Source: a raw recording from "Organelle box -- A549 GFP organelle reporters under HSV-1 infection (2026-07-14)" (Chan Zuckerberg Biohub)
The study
Live human lung adenocarcinoma A549 cells, each well carrying one GFP-tagged organelle marker, are left uninfected or infected with mCherry-tagged herpes simplex virus 1 at MOI 3 and imaged by spinning-disk confocal every 3 hours.

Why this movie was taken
It is one of 18 uninfected control fields for this marker (wells A5 and B5), beside 32 infected fields (C5 and D5); nobody chose it for what it shows. Top left: GFP-PNPLA2, listed as a lipid-droplet marker, as a maximum projection that may not span the cells' whole depth. Top right: label-free phase, one plane. Bottom left: the virus's mCherry channel, one plane; no virus was added here. Bottom right: Hoechst (DNA), one plane. Seven frames, at 0, 3, 6, 9, 12, 15 and 18 h after virus was added to the infected wells; 0.351 µm per pixel. Cells can move, divide or detach unseen between frames. Fluorescence has gamma 0.7 and fixed contrast, and the brightest parts can saturate. Bleaching, drift and focus are uncorrected.

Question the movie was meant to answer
Without virus, how do the GFP-PNPLA2 signal, the cells and their nuclei look over 18 h, as a baseline for the infected wells?

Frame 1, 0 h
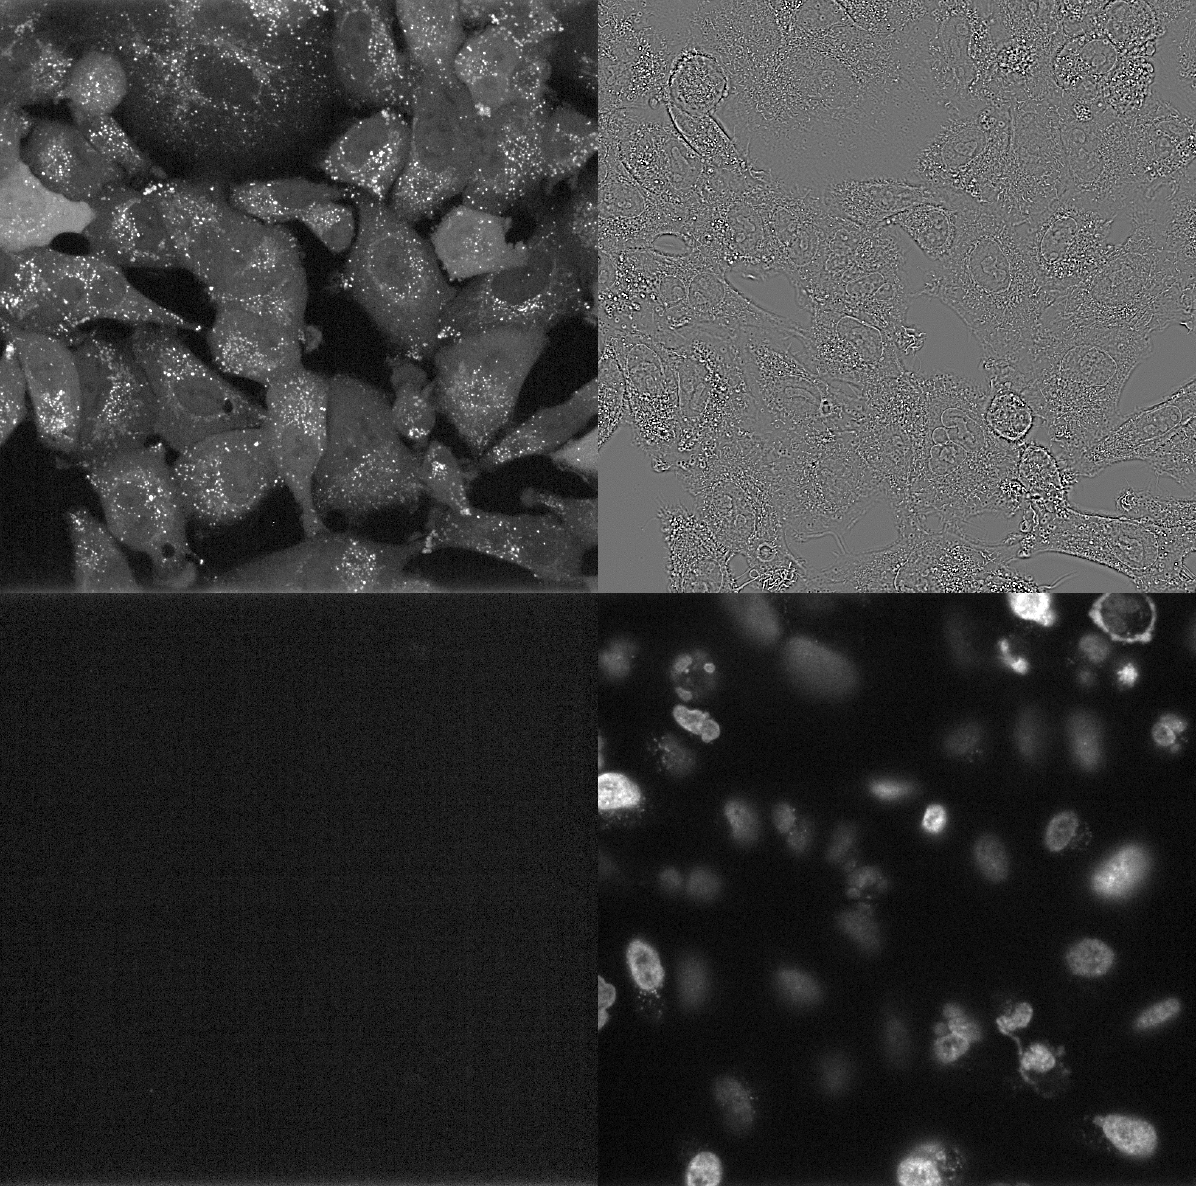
These A549 cells, a lung adenocarcinoma line with alveolar type II features, store neutral lipid in droplets. PNPLA2 (ATGL) starts mobilising that store: at the droplet surface it clips the first fatty acid from triacylglycerol, and other work shows CGI-58 stimulates it while G0S2 restrains it. GFP-PNPLA2 therefore reports where the lipase sits, not its activity or the amount of fat. The infected wells ask whether HSV-1 changes this distribution; this well shows what cells do without virus.

At 0 h the lipase is split between a diffuse cytoplasmic pool and many small puncta, often clustered around the nucleus, probably on droplets, though no lipid dye confirms it. Its level varies between cells: a few are bright and mostly diffuse. The cells are spread and attached, with gaps left to grow or migrate into, and mCherry is essentially blank, as expected.

The culture is not uniformly healthy. Most nuclei are smooth ovals, one very large and possibly polyploid, but several are lobed or fragmented. Two misshapen nuclei, in rounded cells, are joined by a thin DNA thread, which could be a chromatin bridge from faulty division or a sign of dying cells. Such abnormalities cannot be credited to virus. Nuclear brightness is partly a single-plane focus effect.

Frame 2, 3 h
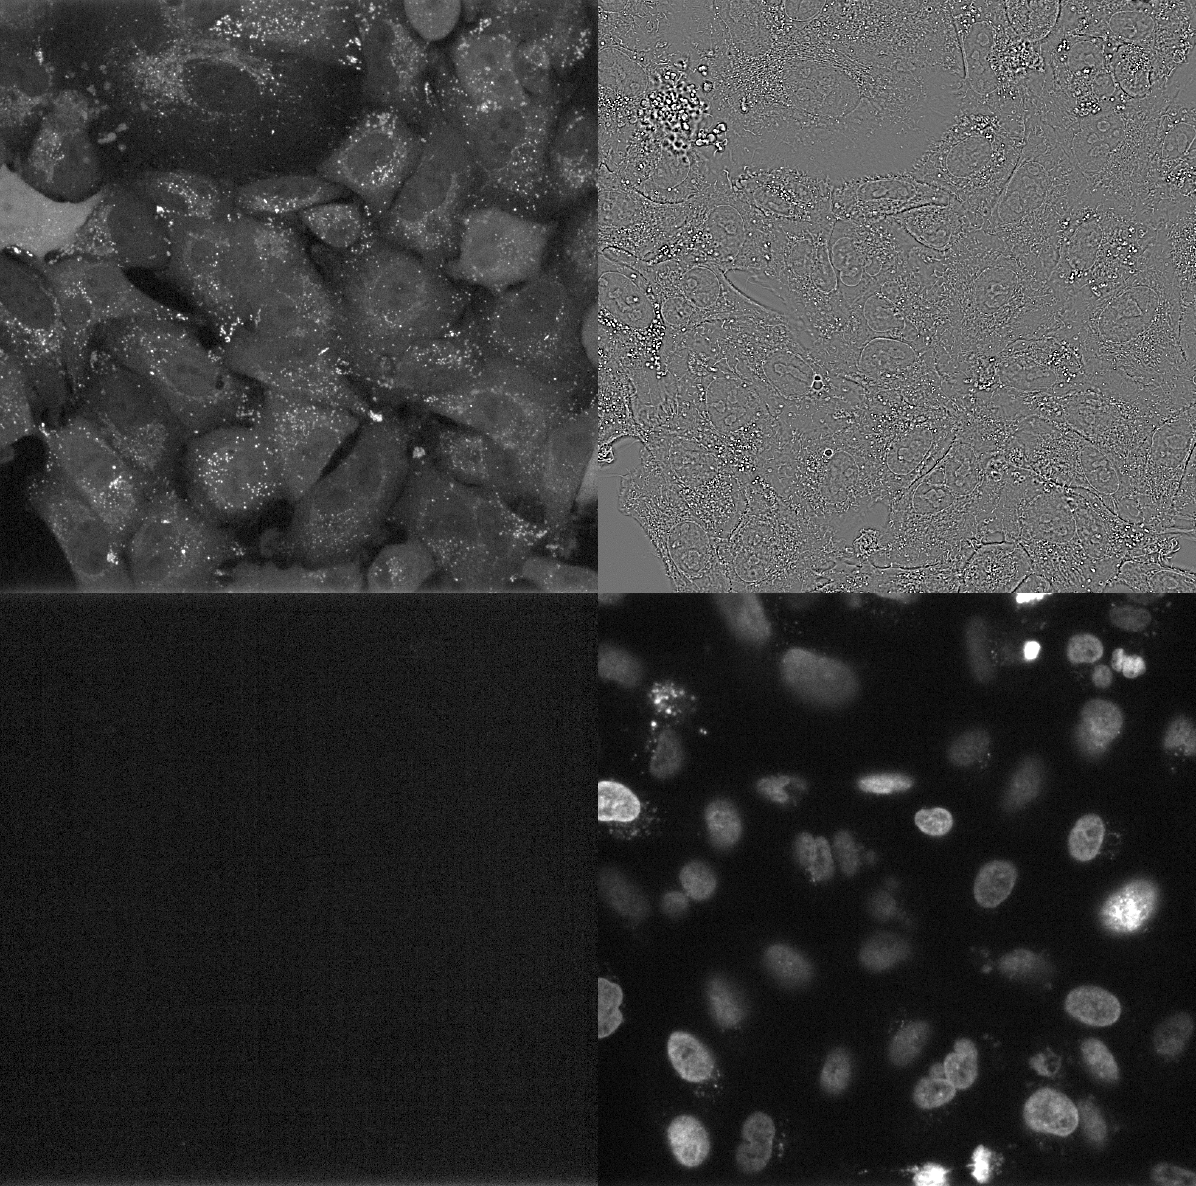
The cells are spreading and crawling into free space, so the layer is now more continuous: the gaps in its middle have largely closed, although open area remains at the lower left edge. Many nuclei look sharper, which could reflect flatter cells or a shift in focus.

The culture is already dividing. At the lower edge a cell has rounded up around a dense chromosome bar about 12 µm long, which fits metaphase, and a second, equally condensed DNA mass beside it, cut by the field edge, is probably mitotic too. The rounded cell keeps a cluster of GFP-PNPLA2 puncta.

In most cells, puncta are fewer or dimmer, down about a quarter per cell area, while the diffuse pool dims less. Lipase may have left droplets, or the droplets may have shrunk through lipolysis, but bleaching or the focal change could also contribute. No virus is needed for this shift, so it matters as a baseline.

Death continues too. The rounded cell beside the giant nucleus, which held condensed DNA bodies at 0 h, has broken into a cluster of vesicles with scattered Hoechst specks, consistent with late apoptosis. A compact, very bright nucleus near the upper edge looks pyknotic. Where the thread-linked cells lay, only a small ragged Hoechst body remains, so at least one may have died. mCherry remains essentially blank.

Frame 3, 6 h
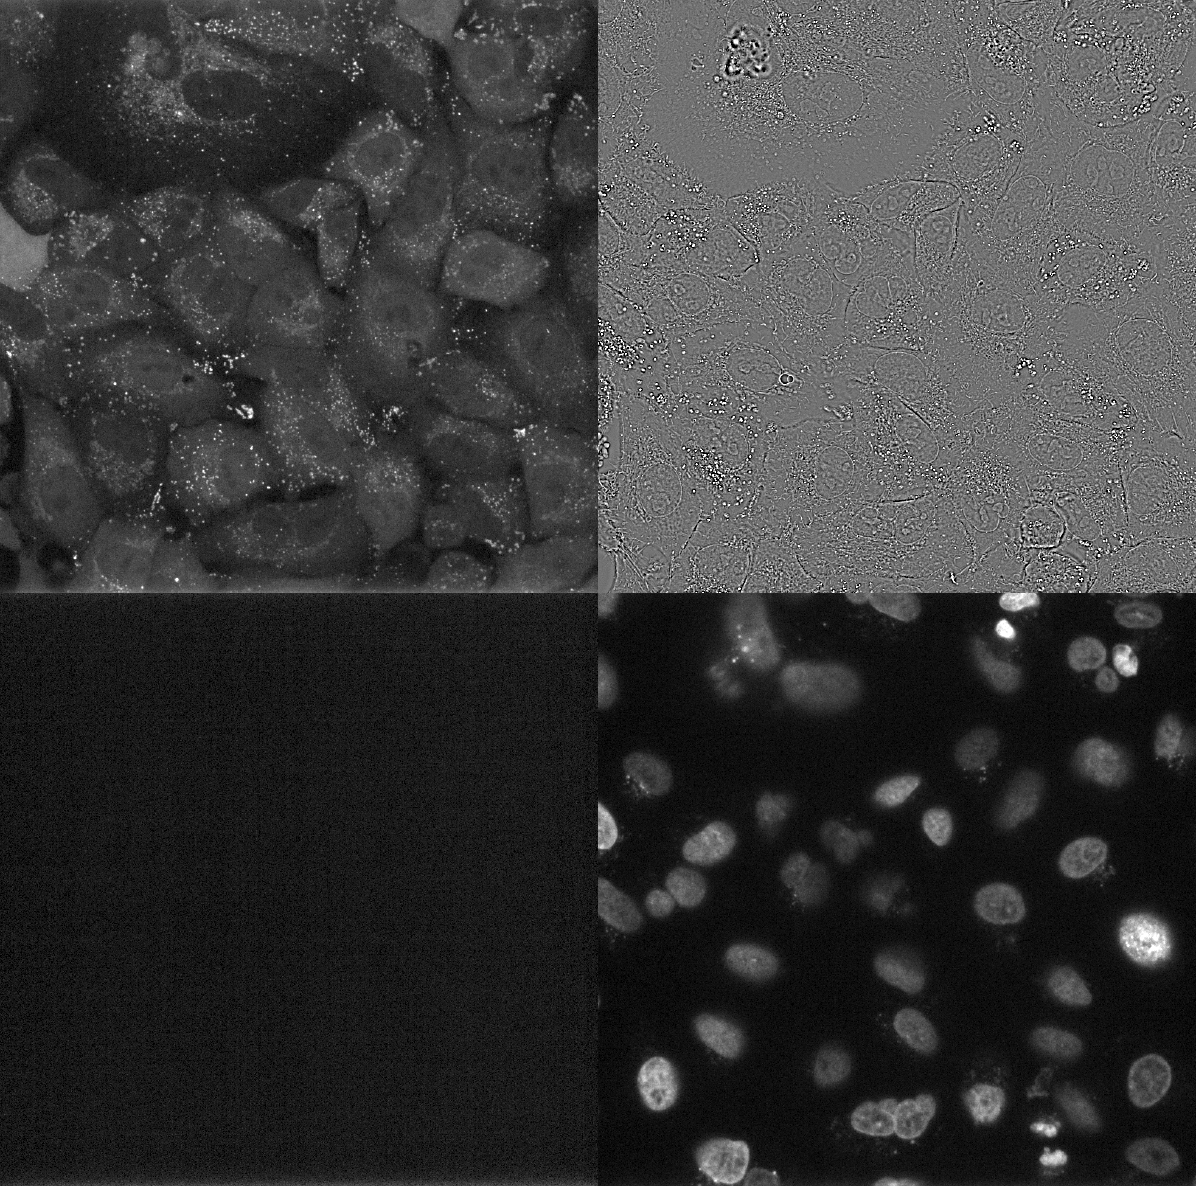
The uninfected cells keep crawling and packing into a continuous layer, and the open area at the lower left edge is now largely covered. The smooth zone around the giant nucleus is probably that cell's thin lamella rather than bare substrate, since sparse GFP-PNPLA2 puncta lie across it.

The lipase still divides between diffuse cytoplasm and puncta. Many cells retain numerous small puncta, so the earlier dimming has not become a uniform loss; some brighter clumps sit near cell borders and could be droplet clusters or debris.

The apoptotic remnant has compacted and now lies beside the giant nucleus, its Hoechst specks overlapping a neighbouring nucleus, while rounded outlines appear in the GFP there. The giant cell or a neighbour may be engulfing it, as epithelial cells can, but it may simply rest on top. The pyknotic nucleus persists.

Division continues near the lower edge. Two compact DNA bars lie parallel, about 11 µm apart, within a rounded outline, as sister chromosome sets do in late anaphase or telophase; this paired geometry fits mitosis better than nuclear fragmentation. The condensed masses at the lower edge 3 h ago are gone, and their daughters cannot be assigned at this interval. mCherry remains blank.

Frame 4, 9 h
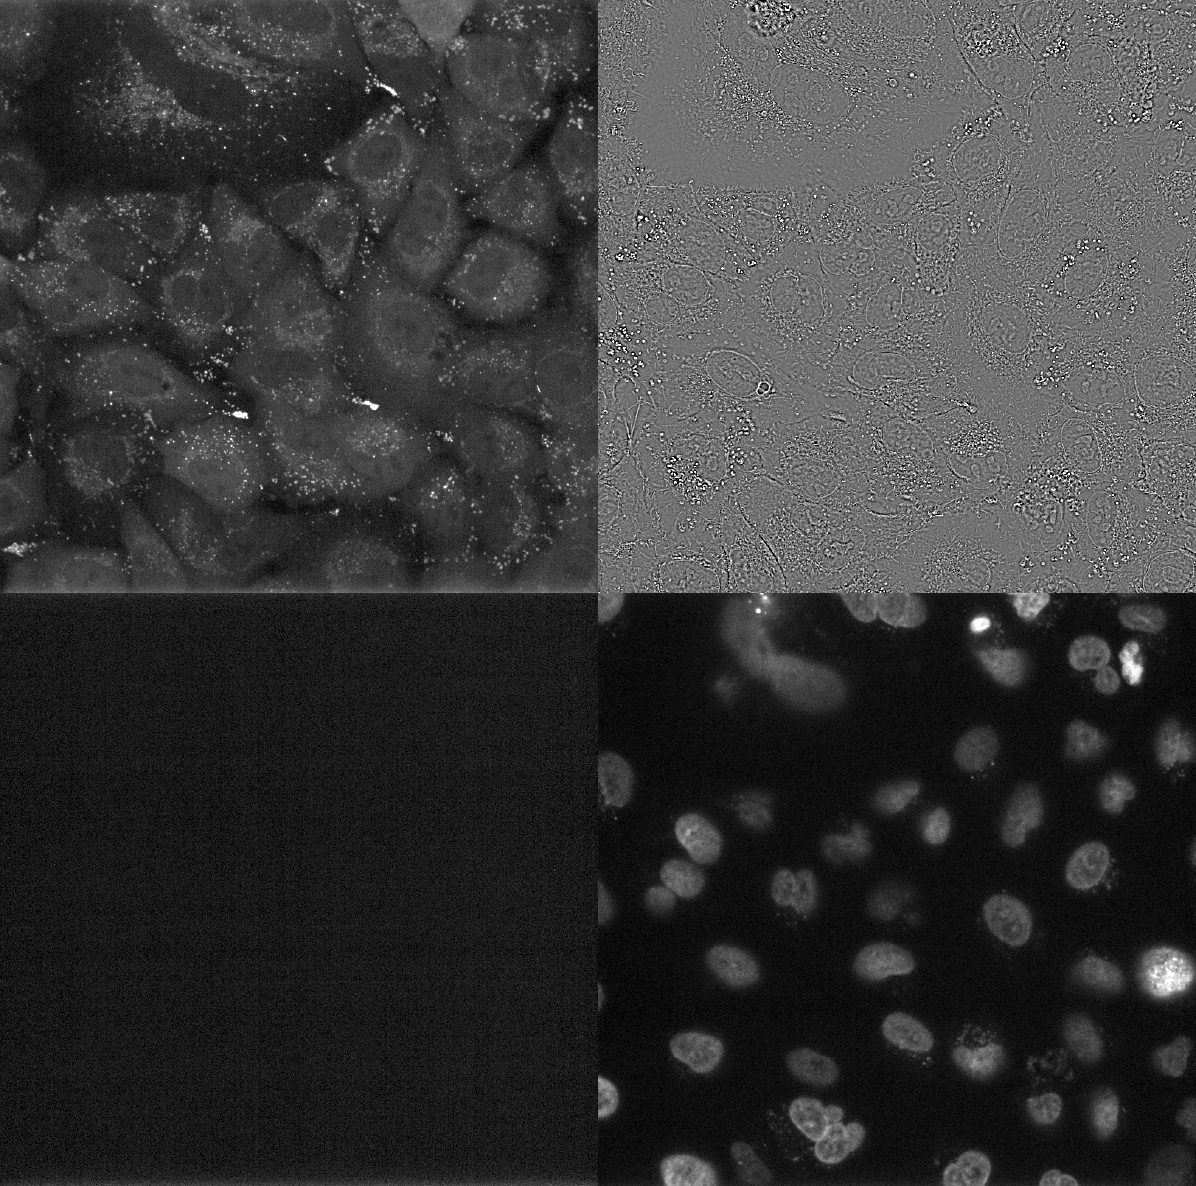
The uninfected culture is proliferating as well as losing cells. Where one broad nucleus lay on the right at 6 h, two smaller nuclei now sit in neighbouring cells, most simply a division completed between frames. The paired DNA bars near the lower edge have gone, more open, interphase-like nuclei lie on either side of their position, and the rounded outline there has flattened, as expected once late mitosis is complete.

Cells still migrate within the layer: a cell with two or more lobed nuclei has moved roughly 20 µm along the lower edge, and the bright, diffuse cell at the left edge has left view or detached.

The apoptotic remnant has shifted toward the upper edge and the rounded GFP outlines beside the giant nucleus have vanished, which weakens engulfment by the giant cell.

GFP-PNPLA2 remains both diffuse and punctate, without uniform loss. Intense elongated bodies at cell borders are probably debris or compacted clusters. mCherry stays blank.

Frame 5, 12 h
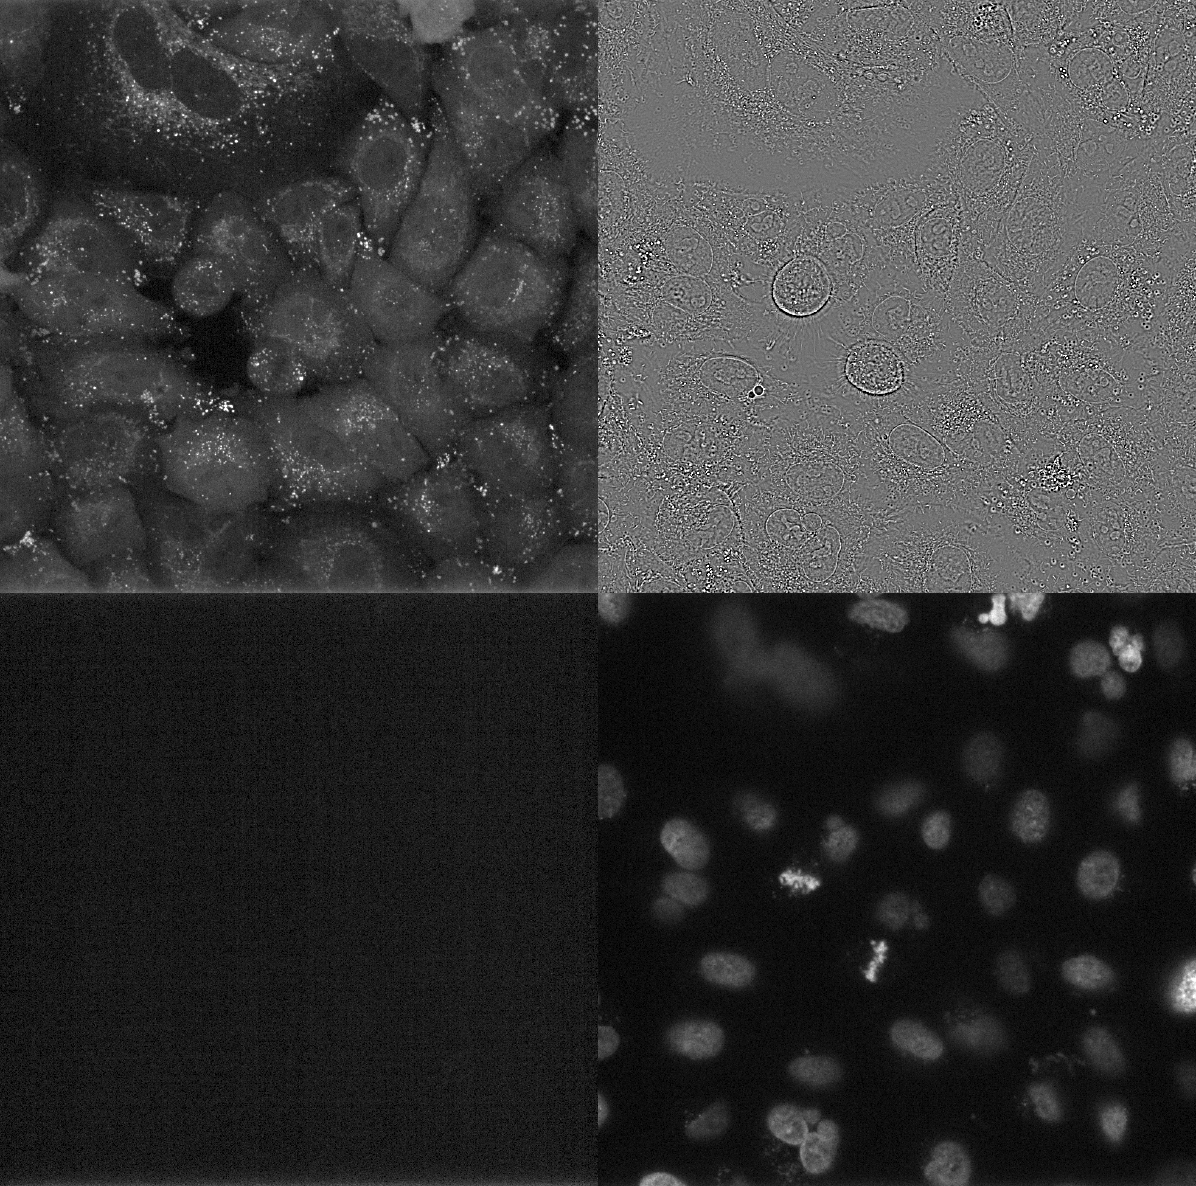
Two neighbouring cells in the middle of the layer are dividing: each has rounded up, with fine retraction fibres in phase and chromosomes condensed into a ragged bar about 15 µm long, indicating metaphase or late prometaphase. Their retraction probably opened the small gap between them. They sit where a lobed and a kidney-shaped interphase nucleus lay at 9 h, so, if these are the same cells, an irregular nucleus here need not mean death. Both keep GFP-PNPLA2 puncta, similar in number but brighter in one, so rounding does not abolish the punctate pool.

Death runs in parallel: the pyknotic nucleus at the upper edge has probably become the connected, very bright lobes with a small round fragment now seen there, consistent with apoptotic fragmentation, and the older remnant has gone from view. The bright, several-lobed nucleus near the upper right is different: it was already lobed at 3 h, so its form alone does not show death.

The "giant nucleus" now looks bilobed or like two nuclei, each a GFP-poor oval ringed by sharper puncta; focus may contribute to that sharpening. The intense border bodies have vanished or become looser clusters, favouring displaced debris or aggregates over stable organelles. mCherry remains blank.

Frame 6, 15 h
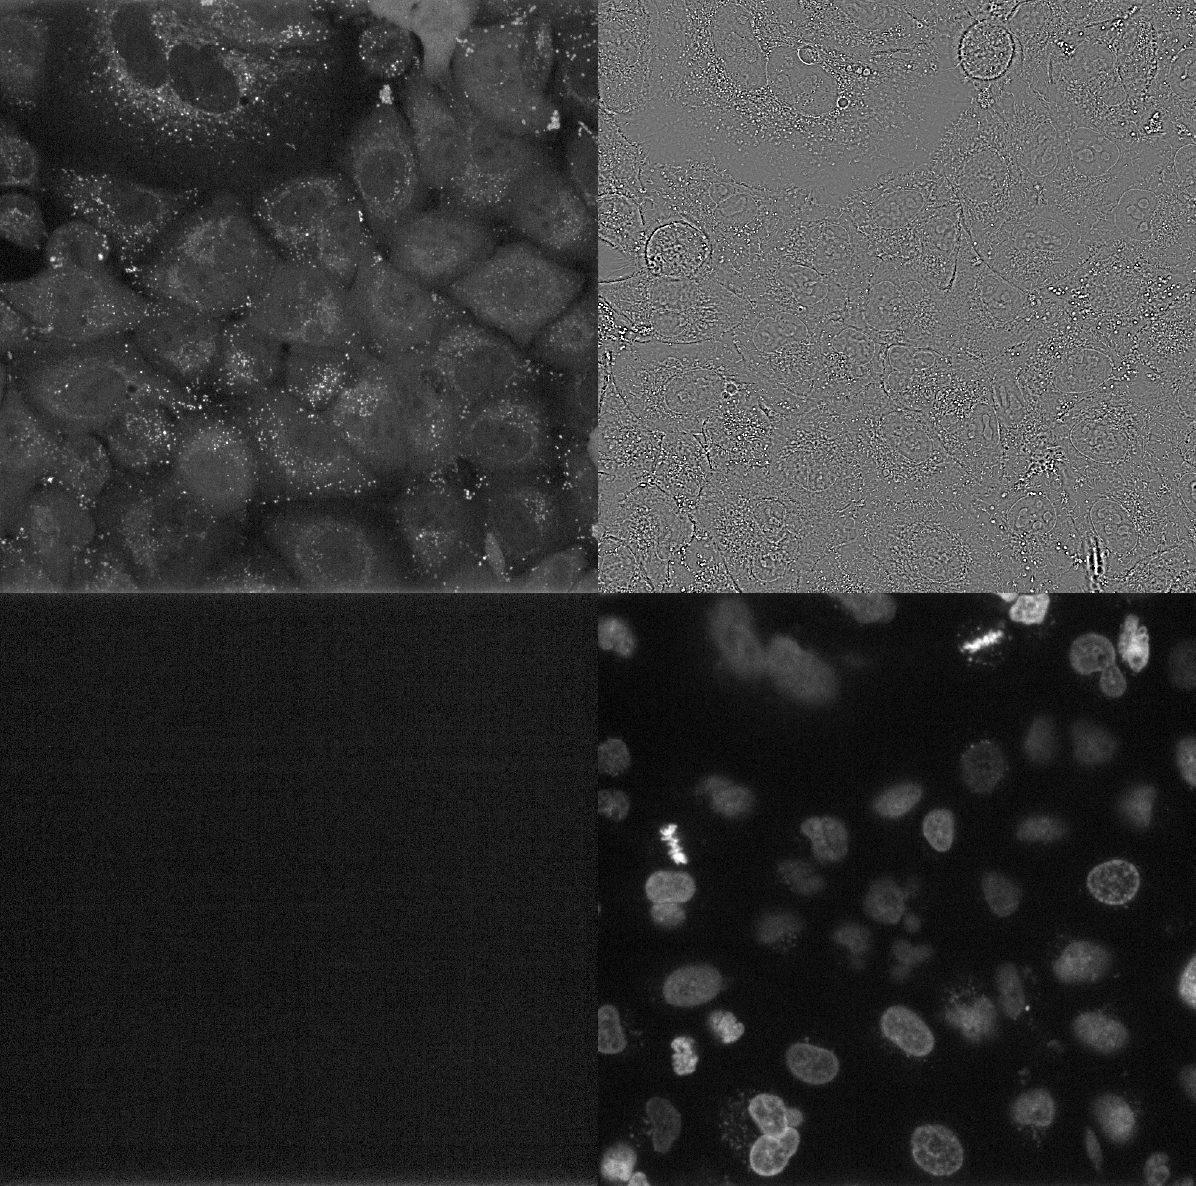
Both mitoses in the middle of the layer have probably finished. The rounded cells have gone, small, dim, mostly irregular nuclei lie around their positions, and the gap between them has closed as cells respread. Nearby cells carry clustered GFP-PNPLA2 puncta, consistent with daughters inheriting them.

Proliferation continues. Lower left, two compact, lumpy nuclei replace one interphase nucleus, fitting sister nuclei just after division. Toward the upper right, one large, grainy nucleus has probably given way to two smaller ones. Two more cells have rounded up with metaphase-like chromosome bars, one near the upper edge and one toward the left, each where an interphase nucleus lay at 12 h. The upper one keeps many puncta.

The giant cell now looks binucleate, with two nuclear outlines in phase as well as GFP and Hoechst. The bright, irregular nucleus at upper right is now one elongated, textured body; it has not broken into separate fragments, which argues against advancing apoptosis.

Several nuclei have bright rims, one with coarse foci as well, perhaps early condensation or better focus. HSV-1 is known to marginate chromatin (PMC5378911), so this virus-free look matters as baseline. mCherry remains blank.

